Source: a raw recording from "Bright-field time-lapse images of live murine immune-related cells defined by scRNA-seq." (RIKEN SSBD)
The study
The depositors filmed single live mouse cells in bright field, then isolated each with an automated cell picker and profiled it by single-cell RNA sequencing, which gave its type. One set covers three cell lines (T cell, leukemia, hematopoietic progenitor); the other covers primary blood CD4+ T, CD8+ T and B cells.

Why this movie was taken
It is one recording of many in a collection linking live-cell images to sequencing-defined types, and was not chosen for any event. It shows one cell assigned to the leukemia line, from the three-line set, apparently imaged as a mixture (inferred from the file name). No treatment or stimulus is recorded; medium, temperature and substrate are unknown. Greyscale transmitted light, Nikon Ti2-E, 20x objective, one focal plane; brightness is optical contrast and depends on focus, not a reporter. 30 frames, 1 min apart, 0 to 29 min. The field is a 32 x 32 µm crop, enlarged 4x to 0.08 µm per pixel, with fixed contrast. The crop appears re-centred on the cell each frame, so travel cannot be read and surrounding objects may shift. Any other cell in view is of unknown type.

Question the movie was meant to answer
What do this cell's outline, size and internal texture look like over 29 min, and do they change?

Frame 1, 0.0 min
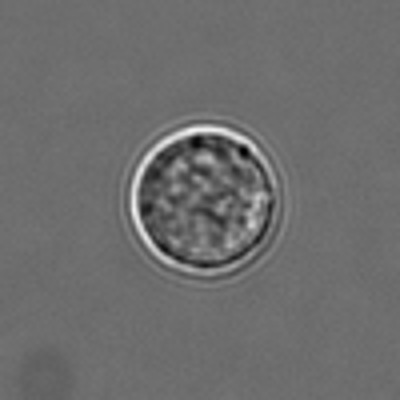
This leukemia-line cell is resting as an isolated, rounded suspension cell, its outline almost a perfect circle, probably held so by tension in the actomyosin cortex beneath its membrane. The smooth edge, about 11 µm across, shows no lamellipodium, uropod or obvious bleb, so the cell is neither visibly polarised nor spread in this plane. Lines of this kind generally grow without firm attachment, have a large nucleus within a thin rim of cytoplasm, and divide repeatedly. Between divisions, pumps and channels hold volume steady while motors and thermal agitation stir organelles.

Without a stain, contrast comes from refractive-index differences. The interior is finely mottled throughout, probably chromatin overlapped by mitochondria and vesicles, and no nuclear border can be drawn. A few compact dark bodies lie just under the membrane, possibly lipid droplets, lysosomes or granules. A brighter granular patch against one flank could be organelle-rich cytoplasm beside an off-centre nucleus, but the rim is also much fainter on that side, so uneven light or tilt may contribute. The intact edge and textured contents suggest a live cell, though nothing here tests viability, and I see no metaphase plate or furrow.

With no recorded stimulus, the film asks how stable this unprovoked state is: whether the cortex keeps its shape, volume holds, and the contents rearrange over 29 minutes.

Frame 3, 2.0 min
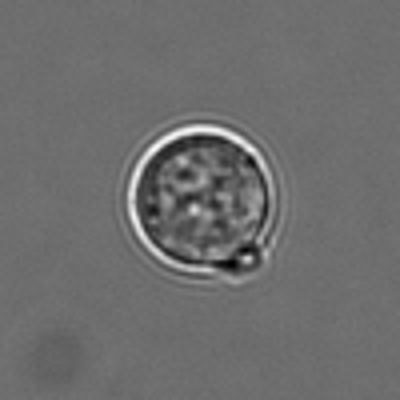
The cell's surface is no longer quiet. At one spot on the flank below the granular patch, the smooth rim breaks up by 1 min, with a faint, low-contrast bulge beyond it. By 2 min a compact refractile knob about 2 µm across sits there, with a dark wedge running from its base along the cell edge. This speed fits blebbing: where the cortex weakens or detaches from the membrane, pressure pushes out cytosol within tens of seconds, and in other cells actin and myosin then reassemble beneath the bleb and pull it in (PMC9337749). The knob could be such a bleb contracting, a small actin-driven protrusion, or a particle or vesicle drifting onto the cell; the fainter bulge beforehand favours the cell's own surface, but not decisively.

The rest of the cortex holds its round shape at about the same diameter, so there is no general swelling or collapse. Inside, the mottling at 2 min is largely the 1 min pattern turned by about 17 degrees, carrying the dark body on the upper flank with it. The cell has therefore rolled slightly as a body between these two minutes, and its contents have not simply been reshuffled. The shaded crescent opposite the knob was already there before the knob formed, so it gives no evidence that contents moved toward the protrusion.

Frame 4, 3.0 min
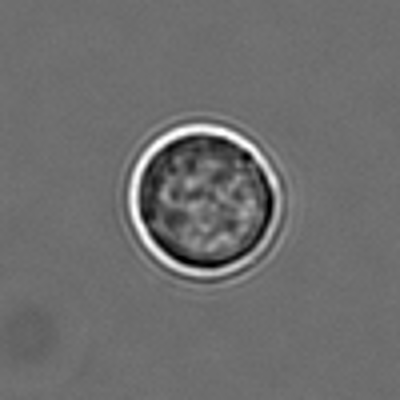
The cell shows a continuous, rounded surface again within a minute. Where the knob and its dark wedge sat at 2 min, the rim is now smooth, with no stub, scar or leak of contents. Appearing and vanishing in about two minutes matches the life cycle of a bleb: in other cells, actin and myosin rebuild a cortex under the detached membrane and haul it back in over 1 to 2 min (PMC4632591). That strengthens the bleb reading, but a particle or vesicle could also have drifted off. The whole rim is thicker and darker than a minute ago and the mottling softer, so the cell has probably changed height relative to the focal plane, and a protrusion lying at another level could be hidden.

The diameter barely changes, so volume seems to be held. The mottling looks different again, which the focus change may largely explain. A compact dark body under the membrane on the upper flank stays almost in place, which argues against a large roll in the image plane. Beside that body the outline is slightly flattened, perhaps from uneven cortical tension.

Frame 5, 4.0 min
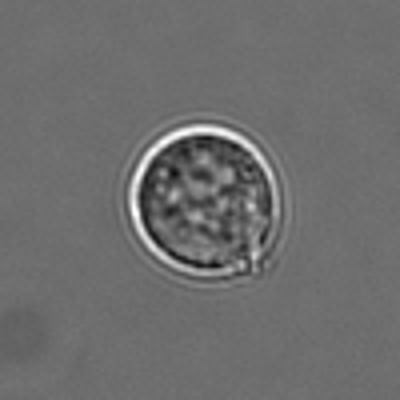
The cell's surface is active again, on its lower flank and in the same sector as the earlier knob. The smooth rim is interrupted there by a cluster of small refractile beads, each under about 1 µm, and a bright streak runs inward from the gap. Recurrence suggests a persistently weak or active patch of cortex and makes a passing particle less likely, though one tethered to the membrane could swing in and out of focus. The beaded, folded look fits a small ruffle or a bleb crumpling during retraction better than a freshly inflated, smooth dome. At 3 min the rim here was smooth, so the cell appears to have resealed and protruded again; but that frame was focused differently, so one lasting protrusion that was briefly out of view remains possible.

Elsewhere the cortex stays round and the diameter is essentially unchanged, so the disturbance remains local. The rim has thinned again and the mottling looks sharper, as expected if the earlier focus is restored, so the changed pattern need not mean that organelles moved. The dark body on the upper flank is also less distinct.

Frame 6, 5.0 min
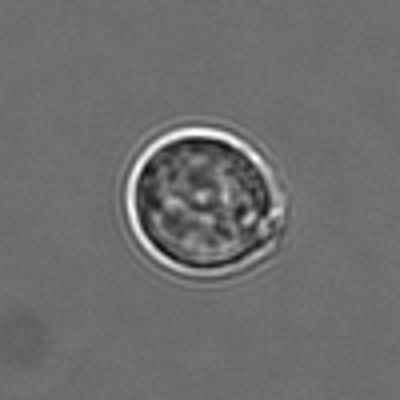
The cell now deforms beyond the protrusion itself: the cortex on either side has straightened and draws the body into a short, blunt taper ending in a refractile, folded knob. A gradient in cortical tension or local actin assembly could do this, and it may be the start of weak polarisation, like a small ruffling front or a uropod-like rear. A faint out-of-focus background spot keeps its distance from the cell to within about 0.5 µm over this minute, so if that spot is fixed the cell is hardly travelling, and no direction of movement tells front from rear.

The active site sits roughly 30 degrees farther around the rim than the bead cluster at 4 min, where the edge is smooth again. Either the cell has rolled, the active patch has travelled along the cortex, or one protrusion withdrew as another formed. The mottling has changed too much to choose, so my "persistently weak" fixed patch is less secure. Activity spanning two frames while the neighbouring cortex bends favours a cell-made protrusion over a loose particle. The opposite side stays round, with no sign of general swelling or collapse.

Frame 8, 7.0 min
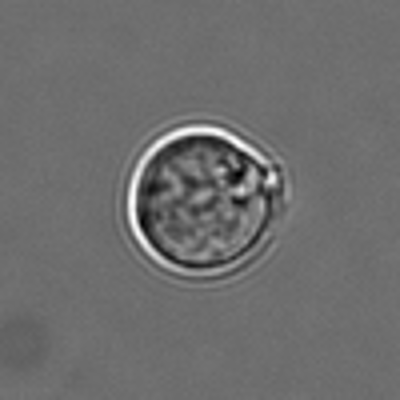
The cell's surface activity surges and then largely withdraws within two minutes. At 6 min a cluster of finger-like or folded projections, reaching about 1 to 2 µm past the body, replaces the smooth rim over nearly a quarter of the circumference. By 7 min most of that sector is smooth again, leaving a refractile knob farther around the rim with a faint veil beside it. Several narrow folds at once fit actin-driven ruffling better than a single pressure-driven bleb, so my early bleb preference now looks weaker, though crumpling blebs remain possible. A loose particle is now very unlikely.

The cortex on one side of the knob has straightened, again suggesting local pulling. Compact bright and dark bodies lie just inside it; these could be organelles, newly engulfed fluid vesicles (macropinosomes), or folds seen through the cell. The active site has shifted again, so activity may travel around the cortex, although rolling could contribute. The rest of the body keeps its round shape and size.

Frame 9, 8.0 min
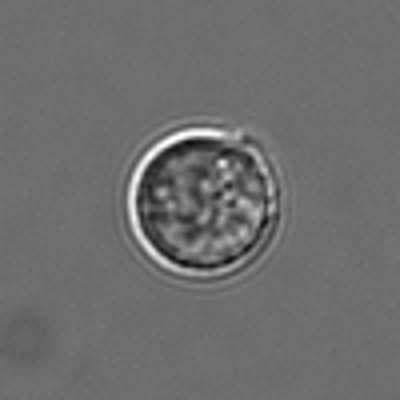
The cell pulls in its knob and relaxes the straightened cortex back to a curve within a minute, but the active sector does not fully settle. Over roughly 70 degrees around the former knob, the rim is now thin, wavy and weakly refractile, with a tiny nub at one end and small beads at the other. Low ruffles lying against the body could produce this, as could a shallow bleb rebuilding its cortex. The quick rounding suggests the pull was transient, so stable polarisation looks less likely.

The nub extends activity about 40 degrees beyond the knob, in the same direction as the recent shifts. That favours cortical activity spreading around the cell, or slow rolling, over random flickering. Inside this sector, small bright and dark bodies replace the larger contrasting ones. They may be vesicles or granules, but a focus change could contribute, and I cannot trace any back to a closing fold, so macropinocytosis remains unproven. Overall size is unchanged.

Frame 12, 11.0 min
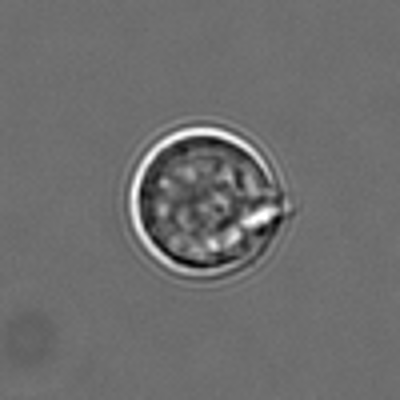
The cell gathers its diffuse activity into a compact protrusion, then replaces it with a deeper structure. At 9 min a faint veil lifts off the upper flank while the neighbouring rim smooths. By 10 min a stubby tuft of several projections stands about 2 µm out, and by 11 min that rim has resealed. Activity now sits roughly 30 degrees away, as a small pointed tip with a bright streak running about 3 µm inward.

Clustered prongs again suit actin-driven folding, though a crumpling bleb could look similar. The streak resembles the one at 4 min and is probably a ridge or fold on the upper or lower surface acting as a lens; a deep membrane cleft or lined-up vesicles are alternatives.

These shifts run back toward the original sector, so one-way spread looks wrong. The cell itself is turning the same way: its mottling matches from minute to minute if turned by about 8 degrees and then 12 degrees. Rolling can thus carry part of the shift, but activity moves nearly 60 degrees over the same two minutes, so protrusion must also start on new cortex. The opposite cortex stays smooth and the diameter unchanged, suggesting a persistent but loose surface asymmetry.

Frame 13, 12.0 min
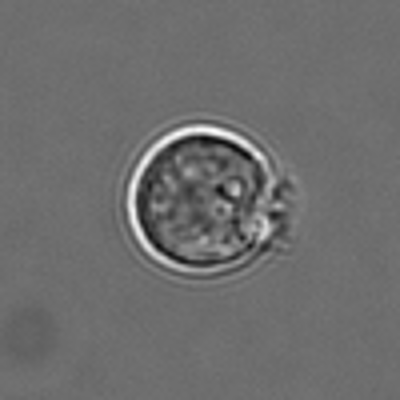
The cell turns its single narrow tip into a broad ruffling front within a minute. Several irregular projections now reach about 2 µm out over roughly 60 degrees of cortex, centred close to where the tip stood at 11 min. Local actin assembly pushing up multiple folds is the likeliest cause; several small blebs crumpling together could look similar. Beneath the tuft the body edge is flattened and lies nearly 1 µm farther in, with a shoulder above it, so the cortex there may be contracting or its membrane may be drawn into the folds.

The bright inward streak has gone just as the ruffles open out, which favours a transient surface fold over lined-up vesicles. A rounded, dark-edged body about 1.4 µm wide now lies 2 to 3 µm inside the active edge, with a smaller ring-like body nearby. These could be macropinosomes, but I saw no fold close, and overlying ruffles or refocused organelles remain possible. The opposite cortex stays smooth and round.

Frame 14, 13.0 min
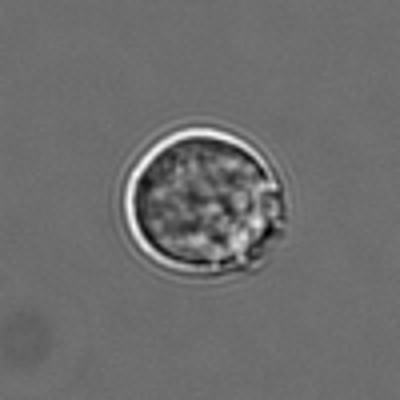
The cell draws in its tall ruffles and spreads the activity along the cortex as a low, scalloped border. Projections that reached about 2 µm now stand about 1 µm, while the disturbed sector grows to about 90 degrees, extending toward the lower flank, where small bright breaks interrupt the rim. The edge that was drawn in at 12 min has filled out, with thin-walled lobes lying against the body. Folds collapsing onto the surface could do this, as could shallow blebs refilling with cytoplasm, so actin ruffling and blebbing may be mixed.

The cell has also rolled: its mottling matches the previous minute when turned by about 20 degrees, toward the lower flank. Part of the spread is therefore the active cortex being carried round. The body is now slightly oval, lengthened toward the active side, and the far upper flank is a little straighter. Tension may be redistributing across the whole cortex, a weak, possibly transient polarity, with no clear volume change.

The dark-edged body from 12 min has lost its dark border, but a smaller pale one lies about where that turn would carry it. This makes a real internal body, such as a vesicle, likelier than an overlying fold, though its origin was not seen and focus may have altered its look.

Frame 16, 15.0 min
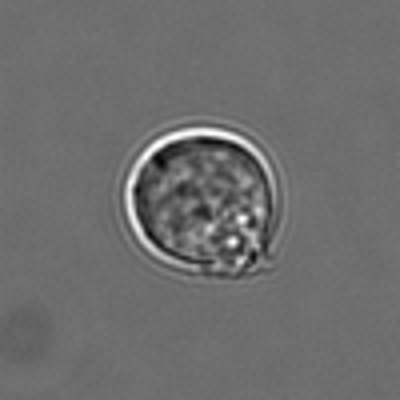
The cell reseals the upper half of its disturbed border and gathers activity into the lower flank. At 14 min the scallops have largely gone, and a pale, finely textured patch about 3 µm wide lies behind a faint, rounded rim. Cytosol filling a shallow bleb, with larger organelles excluded, would look like this, as would a thin ruffle lying over the body. This keeps blebbing in play alongside actin ruffling.

By 15 min the patch is gone. The cortex on both sides has straightened into a short taper ending in a fine, pointed tip, much like 5 min, so local contraction or pulling probably recurs without lasting polarity. The opposite cortex stays round, and overall size hardly changes.

Two compact, highly refractile bodies, each about 1 µm, now lie inside the taper. The upper one may continue a pale, ring-like body seen nearby at 13 and 14 min, which would suit a vesicle, including a macropinosome, better than a passing fold; its origin remains unseen, and focus could explain the brightening.

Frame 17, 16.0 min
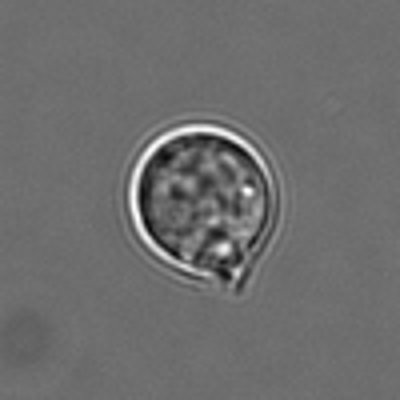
The cell sharpens its taper instead of rounding up again, becoming a short teardrop. The cortex now runs nearly straight down both sides of a point that reaches about 2.5 µm beyond the rounded body, while the rest of the body looks slightly narrower. That suits cytoplasm being redistributed by focused contraction or pulling, with no clear volume change. Since the taper was already forming at 15 min, "without lasting polarity" was premature: this could be a uropod-like pole, a gathered ruffle, or a tether to the substrate. A faint background spot has kept within about 0.5 µm of the same place relative to the cell since 4 min. If it is fixed, the cell has made no net journey despite its protrusions, so nothing marks the point as a front or rear, and a tether is possible but untested.

The point lies about 20 degrees farther round the lower flank, yet the dark body under the opposite cortex barely moves, arguing for a shifting active site over whole-cell rolling. Two refractile bodies remain. If they are the same pair, they have separated from about 2 to 5 µm, one staying within the taper and the other moving away, as independently transported vesicles or granules might; matching across one minute is uncertain.

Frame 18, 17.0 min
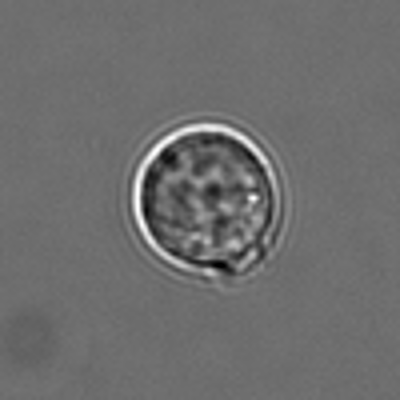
The cell withdraws its point and rounds up within a minute, so the teardrop was another short-lived deformation. This weakens the reading of a stable uropod-like pole at 16 min, and a tether would have had to release or slacken. Both flanks have curved out again and the diameter stays near 11 µm, as expected if the focused pull relaxes and cortical tension restores the sphere without a clear volume change.

The surface has not fully healed. A dark wedge remains near the former base, and beside it a bright, dark-edged strip about 2 µm long lies almost flat along the rim, ending in a small notch. The protrusion may have collapsed sideways into a membrane fold, though a new low ruffle or shallow bleb could look the same.

The refractile body near the side cortex shifts only about 0.5 µm, so it is probably one persistent granule or vesicle. Its former partner in the taper is no longer distinct, leaving open whether that was an organelle or a lens-like fold.

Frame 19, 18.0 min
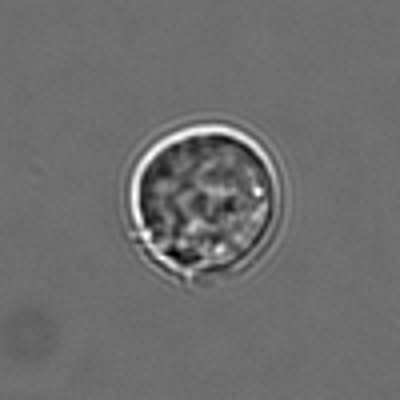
The cell heals the collapsed fold on its lower flank and disturbs a new stretch of cortex farther round within a minute. The rim there is now continuous and curved, while two fine refractile tips, each about 1 µm or less, stand roughly 5 µm apart on cortex that was smooth at 17 min. The edge between them is nearly straight, with a dark patch just inside. A low, broad ruffle with its corners seen as tips could do this, as could local contraction flattening the cortex between two short filopodium-like projections; a shallow bleb is less likely because no dome bulges out.

The centre of activity has shifted by about 60 degrees, yet the refractile granule by the side cortex moves only about 0.6 µm, and in the opposite rotational direction. Simple in-plane rolling therefore cannot explain the shift. Activity has spread or restarted elsewhere, so confinement to one side now looks looser than I suggested. Overall size is unchanged.

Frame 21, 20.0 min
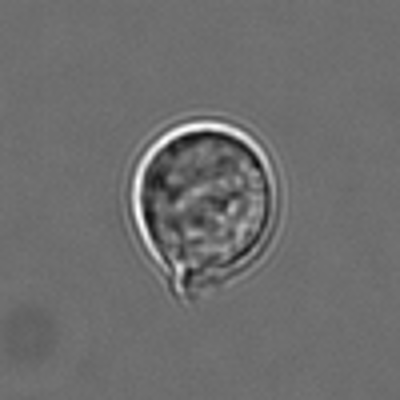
The cell spreads a thin membrane sheet from the disturbed cortex, then gathers much of that activity into a single point. At 19 min a faint, curved veil stands about 2 µm off the rim, roughly between the sites of the two earlier tips, with refractile prongs beside it. That supports two corners of a broad ruffle, but its rounded, low-contrast outline would also fit a shallow bleb, which I played down too much at 18 min.

By 20 min the cell is again teardrop-shaped: one flank is straight, leading to a refractile rod about 2.5 µm long, and a thin flap lies along the other side. Folding and contraction of the sheet is plausible, as is a separate actin-rich projection or tether pulling on the cortex. Recurrent tapering suggests a repeatable local contraction, still without lasting polarity.

A central dark body stays within about 0.5 µm throughout, arguing against large rolling. The bright granule is no longer distinct at the side cortex; it may have moved inward or lost focus.

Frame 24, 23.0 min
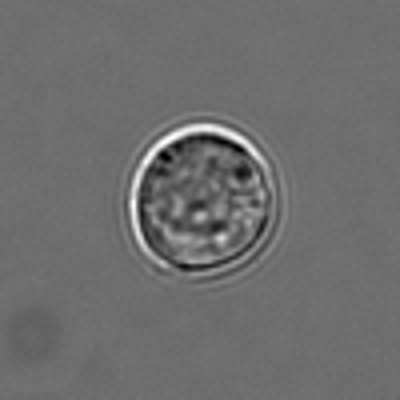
The cell passes through another round of surface activity and then quiets, restoring one of its smoothest outlines since the early minutes. By 21 min the teardrop has relaxed and the straight flank has curved out. Activity now lies about 45 degrees around the rim, as a dark notch beside an intensely refractile body, with low beads along the adjoining cortex. By 22 min a forked tuft about 1.5 to 2 µm long stands between those two sites, and at 23 min it is gone. Actin-driven folds forming and collapsing remain the best fit, with cortical tension probably rounding the cell. A faint kink on the side cortex means activity may not have stopped.

A smaller bright body stays about 2 µm inside the cell after the tuft disappears, so it is more likely a vesicle or granule than a fold. Whether it came from the brighter body at 21 min, and so from membrane uptake, cannot be shown. The central dark body, if it is the same one, crosses nearly 2 µm of the cell between 20 and 22 min and then stops. That could be organelle movement or the cell tipping out of the image plane, so rolling can no longer be dismissed for these minutes. The diameter remains near 11 µm.

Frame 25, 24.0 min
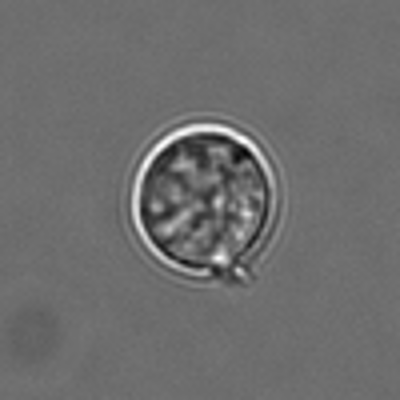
The cell's quiet spell lasts no more than about a minute before a new, compact protrusion forms on its lower flank. A narrow refractile knob now reaches about 2 µm beyond the body, with dark notches at its base, while the kinked side cortex, roughly 60 degrees away, has smoothed. The cell thus seems to be replacing one active site with another. Local actin assembly folding the membrane remains likely, though a small bleb already crumpling would look similar. The adjoining cortex is slightly straightened, perhaps by local pulling, but the rest stays round at about 11 µm, with no clear volume change.

A bright body sits just inside the knob's base, about 1.5 µm farther outward than the one seen at 23 min. It may be the same vesicle or granule, or a new lens-like fold. The mottling has rearranged so much that the central dark body can no longer be followed confidently, so my case against rolling does not extend to this minute; a focus change could also contribute.

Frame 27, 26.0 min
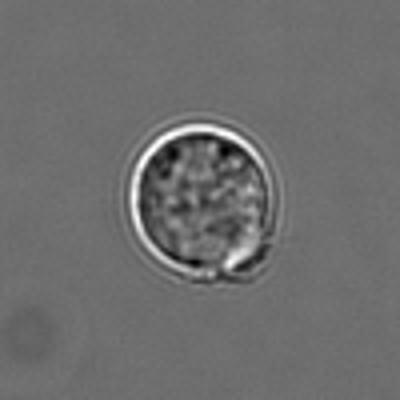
The cell goes through one more cycle: it fully withdraws its narrow knob by 25 min, then disturbs a wider stretch of the same lower flank by 26 min. In the quiet phase the rim is continuous all the way round, smoother than at 23 min, so the cortex can reseal completely within a minute before activity restarts. Yet the sealed cell is not round: it measures about 11.3 by 10.4 µm, its long axis tilted toward the lower flank where the knob stood. Resealing and rounding are thus separable, perhaps because cortical tension takes longer to even out.

The new structure is a low bulge. A bright strip about 3 µm long marks a nearly straight inner edge, with a dark crescent and a faint curved contour roughly 1 µm beyond it. Membrane lifted from an older cortex, as in a shallow bleb, would look like this; a broad ruffle lying along the surface is the main alternative. Small beads on the neighbouring rim fit ruffling, so mixed activity remains plausible.

The bright body at the knob's base vanished with the knob, favouring a lens-like fold over a vesicle. Overall size shows no clear change.

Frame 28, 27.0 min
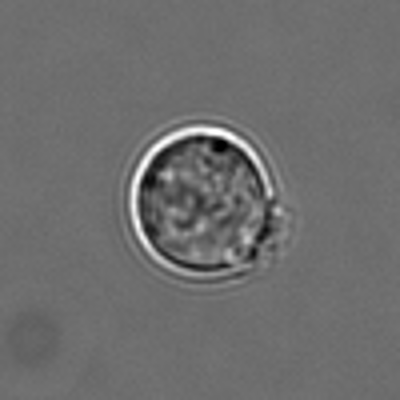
The cell turns its low, smooth-edged bulge into a crumpled, speckled fringe and reseals the lower edge of the disturbed sector. The fringe reaches roughly 1.5 µm past a broken dark line along the body's edge, with a refractile bead at its upper end. Thin actin-driven folds overlapping at different heights would look this grainy. A retracting bleb whose membrane wrinkles as actin and myosin draw it in is the main alternative, and would link this fringe to the bulge at 26 min.

Activity is now centred about 30 degrees nearer the side cortex, overlapping the old site, so spreading along the cortex is plausible. The dark body on the upper flank shifts only about 0.5 µm, arguing against rigid rolling by that angle, although other dark bodies cannot be matched reliably.

The bright inner strip has gone, consistent with a fold or bleb edge. A small ring-like body lies near its place, perhaps a vesicle, with no visible uptake. The remaining cortex stays round, with no clear size change.

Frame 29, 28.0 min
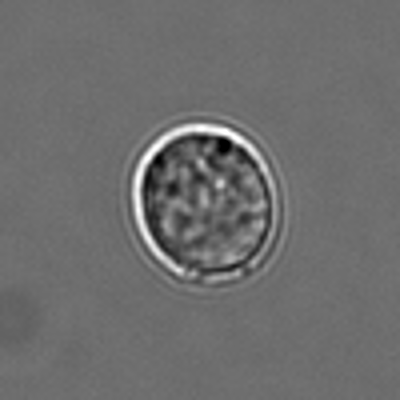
The cell retracts the whole speckled fringe within a minute and reseals the side cortex, but a new stretch of rim is disturbed at the lower pole, which was smooth at 27 min. Two small breaks about 4.5 µm apart flank a bright strip roughly 3 µm long that lies almost flush with a flattened cortex. This could be a low ruffle, with the breaks as its corners as at 18 min, or a very shallow bleb; its slight relief cannot separate them.

Activity has moved about 55 degrees around the rim. The dark body under the upper cortex shifts only about 0.4 µm, while a second, if correctly matched, moves about 1.5 µm in the same sense. Some rotation is therefore possible, but rigid in-plane rolling does not account for the full shift.

The body is now slightly oval, with straighter opposing flanks, as if cortical tension were uneven around it. Its modest lengthening does not establish swelling. The ring-like body is no longer recognisable, so it gives no support for uptake.

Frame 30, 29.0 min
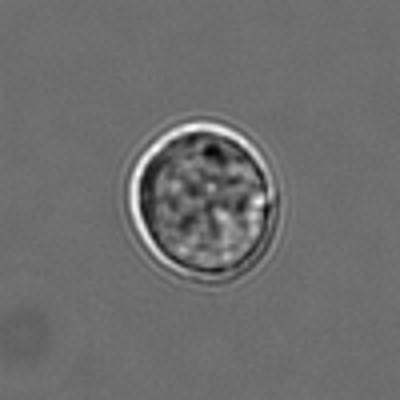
The cell reseals its lower pole within a minute and disturbs the side cortex instead, roughly 75 degrees around. A small dark notch interrupts the rim there, with a bright body just inside. From the notch toward the lower flank, the rim is thin and faintly doubled, as a low membrane sheet or very shallow bleb would appear; tilt or focus could also contribute. The bright body may be a fold acting as a lens, as at earlier knobs, or a vesicle.

The upper dark body and a small bright internal spot, if correctly matched, each shift about 1 µm in the direction the activity moved. Some rotation is plausible, but too little to explain the whole shift. The body stays mildly oval, about 11.4 by 10.4 µm, along nearly the same axis as at 25 and 28 min, so it has not fully rounded up.

Over the film, the cell keeps a similar size and mottled texture while its outline repeatedly ruffles or blebs, within one broad side, and reseals. It shows no division or collapse. It builds no lasting front or rear, yet the opposite cortex never protrudes, which may be a weak, persistent polarity. Restless cortical activity without a recorded stimulus is the safest reading; its molecular cause remains untested.

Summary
This leukemia-line cell keeps a compact body while part of its surface repeatedly protrudes and retracts. In other cells, actin assembly pushes out ruffles, internal pressure inflates blebs, and actomyosin tension retracts membrane and rounds the body; those mechanisms are inferred here. The cell starts smooth at 0 min, forms a knob by 2 min and looks resealed at 3 min, though that frame is focused differently. Activity then recurs as a taper at 5 min, finger-like folds at 6 min and a refractile knob beside straightened cortex at 7 min. Broad ruffles at 12 min collapse into scallops at 13 min, and a taper at 15 min sharpens into a teardrop at 16 min that rounds up by 17 min. A veil at 19 min precedes another teardrop at 20 min. The outline is nearly smooth at 23 min and continuous at 25 min, but a bulge, a fringe and a final notch follow at 26, 27 and 29 min. The cell rolls at times, by about 17 degrees from 1 to 2 min and nearly 50 degrees from 9 to 13 min. It does not divide, collapse or build a lasting front or rear.

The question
The movie answers the question partly. The outline clearly changes: the rim is continuous only at 0, 3 and 25 min, nearly so at 23 min, and disturbed in the other frames, with tapers at 5, 15–16 and 20 min. Resealing is not always rounding: the body is almost circular at 0 min but mildly oval, its length about a tenth more than its width, at 25, 28 and 29 min. Apparent size is steady, about 11 µm across throughout; one focal plane cannot give volume. Internal texture stays mottled, but little of its pattern survives two minutes. Rolling explains part of this, and organelle movement and focus cannot be fully separated from it, so texture is the least certain part. A faint background spot stays within about 0.5 µm of the same place relative to the cell from 4 to 27 min, so if it is fixed the cell makes no net journey then. One cell cannot show what is typical: three other leukemia-line cells in the set often stretch out, with a knob or stalk at one pole and ruffles at another, though one also rounds up for a few minutes and then sprouts similar tufts.

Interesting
1. Protrusions stay on one broad side, and about 110 degrees of the opposite cortex never protrudes. The active site wanders in small steps, averaging 27 degrees a minute against about 60 if the order were random; from 9 to 20 min it sweeps from the upper flank to the lower pole, partly carried by rolling. This could reflect a weak internal polarity, local substrate contact, or a polarised cell like its siblings seen in a rounded phase. I am confident of the bias but not its cause. The rim looks thinner on the active side, so faint folds may be easier to see there, but 2 µm tufts should show anywhere. Labelled actin, myosin and centrosome, filmed in 3D with contact imaging, would test this.

2. Folded tufts and smooth, shallow bulges both occur, so the cell may mix ruffling with blebbing. Confidence is moderate for ruffles and low for blebs. Second-scale imaging of membrane and F-actin, with Arp2/3 or myosin II inhibition, could separate them; in mouse T cells, partial loss of Arp2/3 replaces lamellipodia with blebs (PMC7028084).

3. Bright bodies appear just inside active cortex (7, 15, 24 and 29 min). They could be macropinosomes, which feed some cancer cells (PMC9012786), but the one at 24 min vanished with its knob, favouring a lens-like fold. A dark-edged body at 12 min is a better vesicle candidate, because a pale body at 13 min lies where the cell's turn would carry it. No uptake was seen, so confidence is low. Fluorescent dextran, with and without the macropinocytosis inhibitor EIPA, would test it.

